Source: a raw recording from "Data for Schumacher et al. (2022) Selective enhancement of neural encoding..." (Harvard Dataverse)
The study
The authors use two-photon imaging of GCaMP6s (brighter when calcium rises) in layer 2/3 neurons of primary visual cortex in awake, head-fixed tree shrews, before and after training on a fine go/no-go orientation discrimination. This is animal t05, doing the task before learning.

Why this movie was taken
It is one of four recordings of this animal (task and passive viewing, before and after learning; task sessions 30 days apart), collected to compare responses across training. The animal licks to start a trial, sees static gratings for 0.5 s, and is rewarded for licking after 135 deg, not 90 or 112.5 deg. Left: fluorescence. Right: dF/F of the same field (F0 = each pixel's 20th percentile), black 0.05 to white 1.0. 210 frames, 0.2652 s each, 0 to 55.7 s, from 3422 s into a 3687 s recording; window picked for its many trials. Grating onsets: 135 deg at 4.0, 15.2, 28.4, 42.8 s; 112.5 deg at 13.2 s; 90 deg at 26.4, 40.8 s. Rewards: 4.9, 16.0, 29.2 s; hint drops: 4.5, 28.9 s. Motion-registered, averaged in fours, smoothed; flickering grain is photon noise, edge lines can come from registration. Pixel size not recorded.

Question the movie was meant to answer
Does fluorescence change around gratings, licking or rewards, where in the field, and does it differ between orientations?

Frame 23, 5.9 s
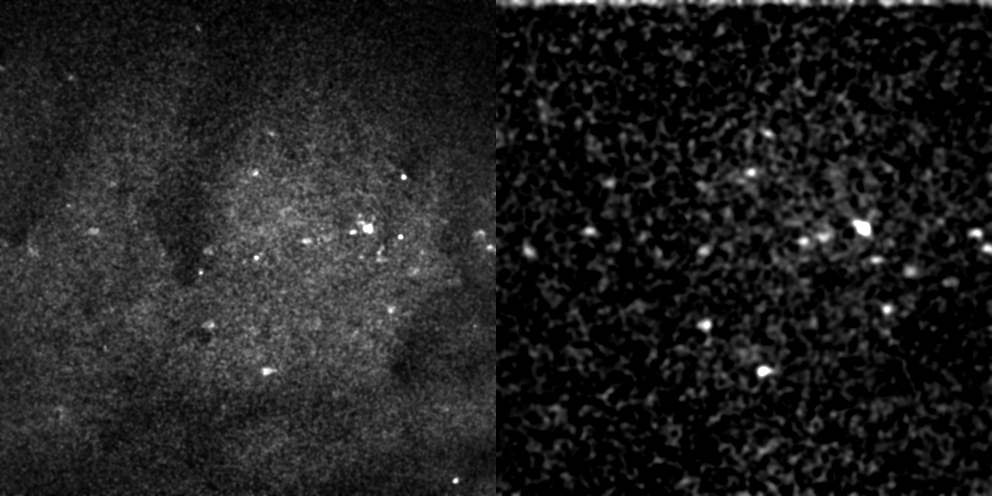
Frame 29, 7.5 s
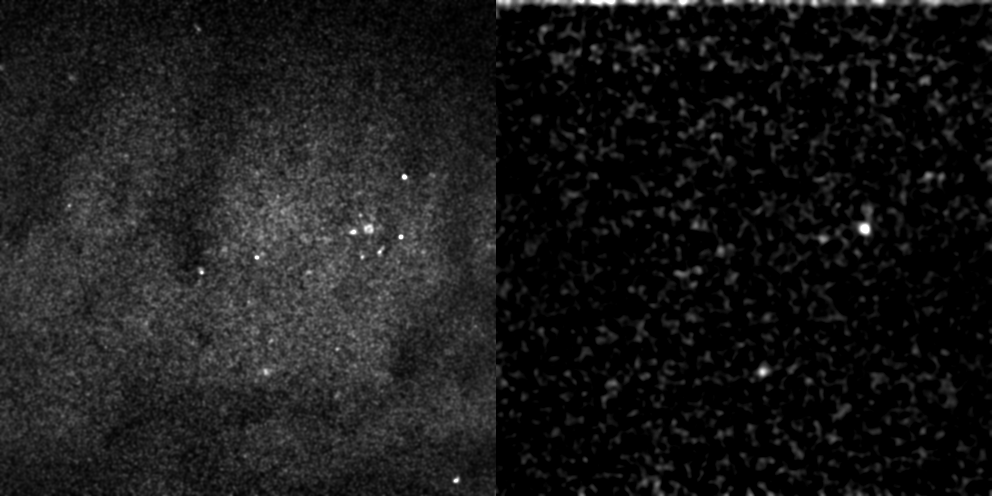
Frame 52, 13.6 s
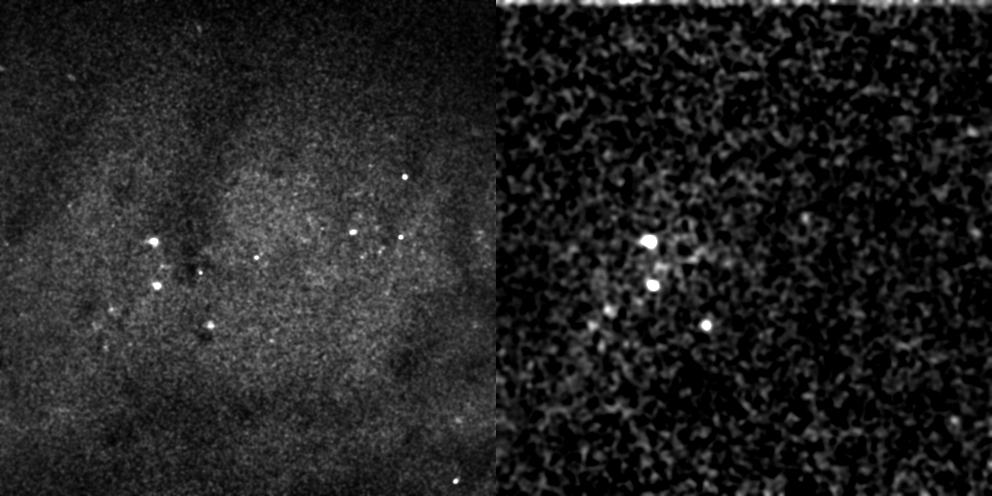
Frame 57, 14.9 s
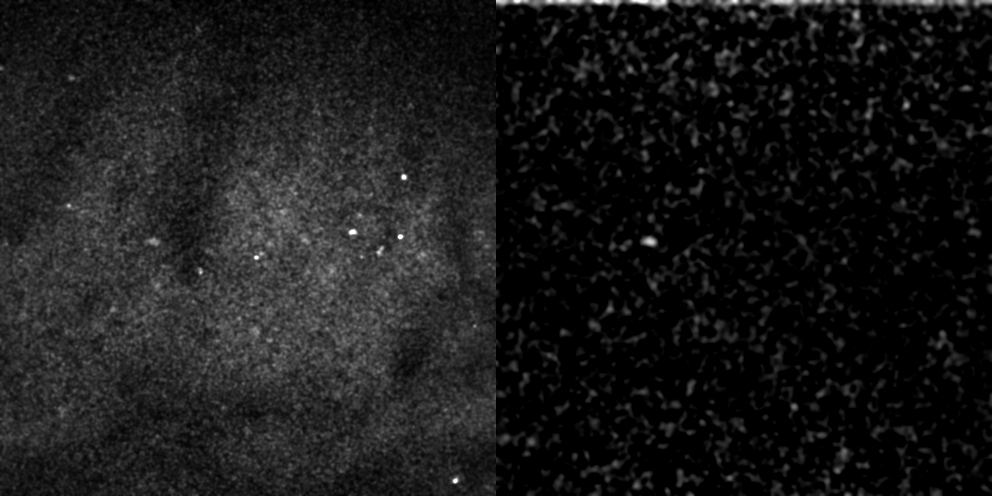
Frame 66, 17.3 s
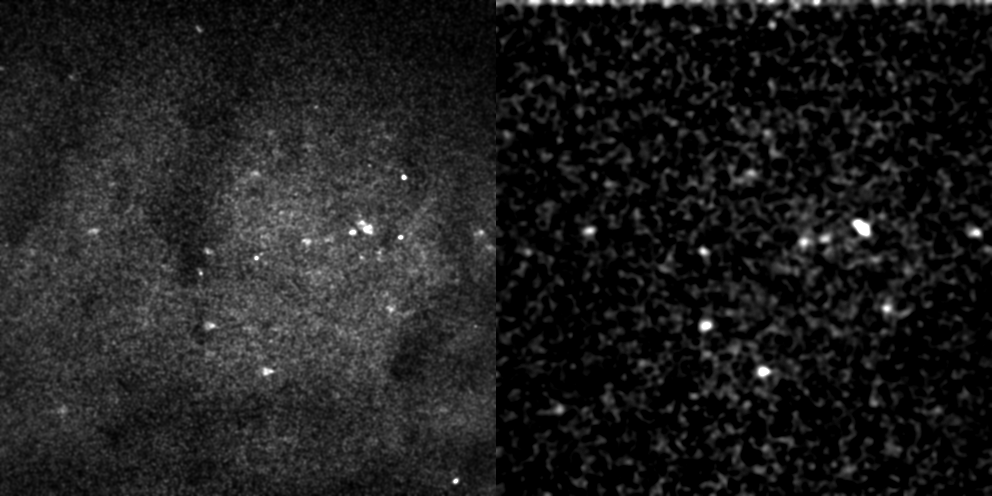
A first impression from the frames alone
The late group after 135 deg includes cells that answer the non-target gratings, but not the 90 deg leader. In the frames, the mid-field site lights up after 112.5 deg (14.1 s) and 90 deg (26.9, 27.7, 41.6 s), and also in late rounds after 135 deg (5.9, 17.3, 18.9, 46.1 s). The site beside the vessel does the same (14.1, 27.7 s; 6.1, 17.3, 30.1, 45.8, 46.1 s). The 90 deg leader's flank neighbour (26.9, 27.7, 41.6 s) reappears at 5.9 and 17.3 s. The lower-flank 90 deg cell reappears strongly at 30.1, 30.9, 45.8 and 46.1 s. Positions match to within a few pixels. These sites are weak or absent in the early 135 deg responses, and the strongest 90 deg cell stays silent in the late rounds. The notes treat the late group as separate from the visually driven cells. Inference: after the target, part of the non-target population is recruited, by offset rebound, an eye movement, a lick or arousal signal with mixed selectivity, or partial reactivation. The 2.5 s delay in the fourth trial argues against simple offset rebound.

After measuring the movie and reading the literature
Late firing in vision cells is not target-specific
In a tree shrew's visual cortex, three cells that respond to unrewarded striped images fired again one to three seconds after some presentations of the rewarded image, but this re-firing was seen in only 1 of 20 checks in a recording 30 days later, where the accompanying late group also followed unrewarded images.

What went against the claim first. The claim is that, after the rewarded 135 deg grating, part of the non-target population is recruited. A fresh late rise at the four sites is present in 9 of 16 site-trials (flank 4 of 4, mid-field 3, lower flank 2, vessel 0), and in 1 of 20 in the recording 30 days later, which is chance. The vessel site is as active with no grating. The leader has one small rise, in trial 4. Licks, gaze and screen content could not be tested.

What is seen. Late and non-target signals at each site come from the same spot within about 2 px, with sub-pixel drift. Flank, mid-field and lower-flank cells answer 90 and 112.5 deg, answer 135 little at first, and rise late in some trials, while the leader is far weaker late (at most 3.7 against about 30). So three cells show the described dual activity in this movie.

Why 'after the target' fails. All three non-targets in this movie were followed two seconds later by 135, so a non-target alone was never tested. The later recording has that test in the same field. Of six late-only cells chosen in the first movie, five and three fired late after non-targets shown alone, four after an unrewarded 135 (already within 0.75 s), and none and two after rewarded 135 trials. After the five non-targets followed by another grating, none fired. The late pattern correlates 0.66 and 0.55 with the windows after non-targets alone, above every off-trial window (maximum 0.38), and 0.15 and 0.19 after rewarded targets. It does not resemble the first movie's non-target pattern (0.17, p=0.20). In the first movie the group did follow rewarded targets, so reward neither causes nor prevents it.

Overlap above chance is undecided: 8 of 18 against 11 of 43, p=0.22; p<0.05 in 6 of 18 dependent variants.

Reading (inference). A bout of unlogged cause, perhaps gaze, licking, arousal or a screen event, recruits V1 cells with little regard to grating preference. Delays of 1.1-1.2 s in three trials and 2.4 s in the fourth, with a split third trial, argue against a single fixed latency. Averaging blurs onsets by tenths of a second, too little to create these peaks; slow decay is excluded only for the 9 fresh rises.

Nearest opened paper: mouse V1 cells answer saccades with preferences unrelated to visual tuning. What is left as new is a description only: a late group recognisable 30 days apart in one tree shrew, from two excerpts. The source paper could not be opened, so whether it reports this is unknown.

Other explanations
1. Target- or reward-linked recruitment of non-target cells: ~5%. For: in the main movie late rounds follow only 135, three of four rewarded. Against: all 3 main non-targets were followed 2 s later by 135, so non-target-alone was never tested there; in the post movie the late group follows 2 of 2 non-targets alone and is absent or weak (0 and 2 of 6 cells) after 2 of 2 rewarded targets; main trial 4 is unrewarded and has it.

2. Outcome-linked signal (for example licking on an unrewarded trial): ~15%, inside the best class. For: 0 of 5 non-targets followed by another grating show it, 2 of 2 shown alone do. Against: it also follows three rewarded targets in the main movie and not those in the post movie; licks unseen.

3. Non-target cells overlap the late group above chance: ~15%. For: with >=2 rounds in both, odds ratios 3.9-27.5 in 18 variants, p<0.05 in 6 (main 4 of 9, post 2 of 9, not independent). Against: 8 of 18 vs 11 of 43, p=0.22; 90 in both, p=0.07; graded correlation 0.17, p=0.20. Generally active cells inflate it.

4. Fixed-latency offset or rebound: ~10%. For: 1.1-1.2 s recurs in three main trials. Against: 2.4 s in trial 4; absent in post rewarded 135 trials.

5. Different neighbouring cells or crosstalk: ~3% for flank, mid and lower flank.

6. Slow GCaMP6s decay: excluded for the 9 of 16 fresh rises in the main movie; NOT excluded for the other 7 or for 19 of 20 in the post movie.

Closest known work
NEAREST: PMC9534749 (Miura and Scanziani 2022), opened at passages, a check. Mouse V1; 66% of neurons respond to saccades on a grey screen, 72% of cells responding to both pseudo-saccade tests also respond to real saccades, with uncorrelated direction preferences. Same kind: visual cells also driven by a second signal unrelated to their tuning. Differs: mouse, tracked eyes, no grating task. Left as new here: only a description, that a late group in tree shrew V1 recurs 30 days apart in this task; no link to saccades is shown.

PMC10506534 (King 2023), opened at passages, a check: saccade-responsive cells lack distinct visual properties. Differs: mouse, measured saccades.

PMC4537103 (Funayama 2015), opened at passages, a check: late V1 response peaking 0.4-2.0 s after brief flashes in naive mice, orientation-selective and preferentially reactivating the early population; no evident late LFP for flashes over 200 ms. Differs: 500 ms gratings and variable delay here. Its early/late overlap fits the late vs early-135 correlation here (0.46), though calcium decay inflates that.

PMC9247711, opened at passages, a check: 17% of frontal axons in V1 correlate with licking, modulated by reward, in a go/no-go task. A possible input; axons, not V1 cells.

PMC7237886, opened at passages, a check: reward enhances stimulus-specific representations; no late group in the passages read.

PMC10590415, PMC6137817: abstracts only.

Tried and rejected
Tests the claim needs: (a) same cell: run, passes; (b) fresh late rise: run, 9 of 16 main, 1 of 20 post; (c) specificity to target: run in post, fails; (d) overlap above chance: run, undecided; (e) alignment to licks, saccades and screen, and whole-session tuning: cannot be run, data not in the files.

Processing: averaging of four frames (0.265 s) and 0.7-frame smoothing blur onsets by a few tenths of a second and could shift an early/late boundary, but cannot make a peak 1-3 s later. Spatial smoothing (1.2 px) cannot merge cells tens of pixels apart; cells overlapping within a few pixels or in depth cannot be excluded. Gamma and 8-bit display were inverted before measuring; bright cells clip. The excerpt was picked for many trials, so 7 gratings per movie and rates may not represent the session.

Rejected: first post lookup took the nearest bright spot and mis-assigned one late cell, redone with a fitted shift model, residual below 0.8 px. A bright post spot near the lower flank is the second lower-flank cell (18-20 z after 90), not the cell in the claim. Haze maps not relied on, decay contaminates them.

